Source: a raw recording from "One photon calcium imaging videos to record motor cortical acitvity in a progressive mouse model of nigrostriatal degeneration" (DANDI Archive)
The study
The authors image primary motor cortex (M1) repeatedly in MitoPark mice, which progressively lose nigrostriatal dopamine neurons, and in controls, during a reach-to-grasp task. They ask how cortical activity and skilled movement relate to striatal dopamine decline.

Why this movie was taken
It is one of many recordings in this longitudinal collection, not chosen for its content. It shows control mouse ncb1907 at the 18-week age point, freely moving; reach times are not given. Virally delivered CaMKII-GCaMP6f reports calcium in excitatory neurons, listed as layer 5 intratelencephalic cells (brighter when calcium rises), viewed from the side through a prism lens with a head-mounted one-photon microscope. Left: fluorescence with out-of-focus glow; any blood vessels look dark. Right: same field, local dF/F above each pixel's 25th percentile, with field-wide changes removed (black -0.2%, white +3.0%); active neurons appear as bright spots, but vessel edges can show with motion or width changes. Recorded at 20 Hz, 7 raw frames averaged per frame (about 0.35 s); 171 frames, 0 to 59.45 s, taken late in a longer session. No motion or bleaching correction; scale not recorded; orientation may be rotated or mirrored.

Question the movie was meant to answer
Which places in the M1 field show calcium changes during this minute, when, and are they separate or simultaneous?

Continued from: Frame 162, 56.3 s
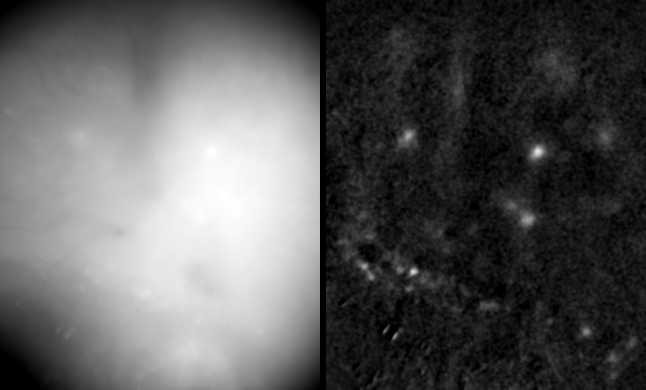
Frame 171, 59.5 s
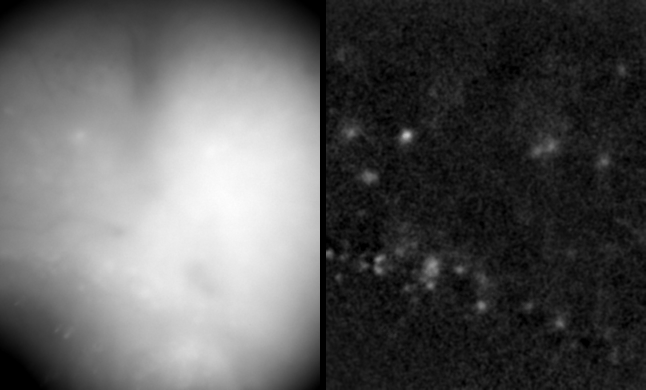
M1 passes activity from a few isolated neurons to a wider set of cells as the tissue settles. In the tissue with weaker raw fluorescence, the long-active neuron that began firing again at 56.0 s peaks near 57.4-58.1 s and tapers but is still bright at 59.5 s. It stays compact, shows in raw fluorescence and remains bright once the tissue is still, so it probably fires repeatedly. A smaller cell just above the border rises from 56.7 s and is weak by 58.8 s, as after a short bout. Across the vessel, the upper cell dims by 58.1 s and holds weakly until an adjoining site joins it at 59.5 s, while the lower pair fades.

The border row brightens through 57.4-58.1 s alongside ripples and dark-pale vessel flanks. This is the largest tissue shift of the minute, and the row dims as the shift ends by 58.8 s, so displacement probably adds to any firing. At 59.5 s, with those signs gone, beads farther along and two soft cells near the bright neuron are up, making calcium likelier.

Over the minute, staggered firing predominates, with occasional overlapping bouts that could reflect shared input.

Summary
Layer 5 intratelencephalic neurons, which in general project to other cortical areas and the striatum, raise calcium when they spike, and GCaMP6f reports this. Over the minute, small and changing sets of M1 neurons were active against a mostly quiet field. A scattered set at 0 s thinned by 5.9 s, was replaced by 10.5 s and largely quietened by 12.2 s. Border cells, rising from about 8 s, then dominated until about 20 s. Neurons on both sides of the probable vessel had overlapping bouts at 22-26 s and about 30 s, followed by a lull at 32.5-33.2 s. A cluster across the vessel was recruited at 36-37.4 s; most of it declined, but some members fired again near 39.5 s, as the border reached its widest activity at 39-40 s. One first-side neuron, bright at the start and again at 23-32 s, stayed active from about 35 to 48 s and returned from 56 s. Some cells faded within about a second, as after short bursts; others stayed bright for seconds, probably through repeated firing. Tissue displacement, largest at 57.4 s and next at 43.0 s, intermittently obscured the border.

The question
The movie answers this partly. Calcium changes occur at compact sites on both sides of the probable vessel and along the border with dimmer tissue. Their timing is mostly separate: the sets differ at 0.0, 12.2, 41.6 and 59.5 s, and neighbours hand over at 6.6-8.0 and 40.2-41.6 s. Some overlap, notably at about 24, 30 and 36-37.4 s, but they then decline separately. Field-wide changes are removed from the dF/F view; raw fluorescence shows only swings of about 1%, the largest a rise near 20 s and a fall by 21.7 s, whose cause (neuropil calcium, blood volume or movement) is unresolved. Border timing is least certain near 12.2, 27-28.3, 43.0 and 56.3-58.1 s, when the tissue shifts most. The movie cannot link activity to reaching or dopamine.

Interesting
1. One neuron beside the vessel has four seconds-long bouts: the opening seconds, 23-32, 35-48 and from 56 s. At about 24 s it is joined by several of the same sites that were active with it at 0 s, so a loosely shared ensemble may recur, perhaps tied to posture or a repeated action. Confidence is high in the cell's recurrence, low in the ensemble's and its meaning. Motion-corrected traces aligned to behavioural video could test this.

2. Neighbours across the vessel rise together at 36-37.4 s but stop separately, and some restart near 39.5 s while others keep fading. Common input could recruit them while intrinsic excitability or inhibition sets duration. Confidence is low from one episode. Source extraction, repeated-event correlations and two-photon imaging with local inhibitory perturbation could test this.

3. The border holds a dense row of active sites beside fine dark lines, probably vessels. It brightens during some shifts, yet its widest activity, at 39-40 s, comes while the tissue is nearly still, and the number of active sites does not follow displacement over the minute. It could mark a layer or labelling boundary. Confidence in real firing there is fairly good; a link to movement is not shown. A calcium-independent reference fluorophore, accelerometry and registered histology could clarify it.

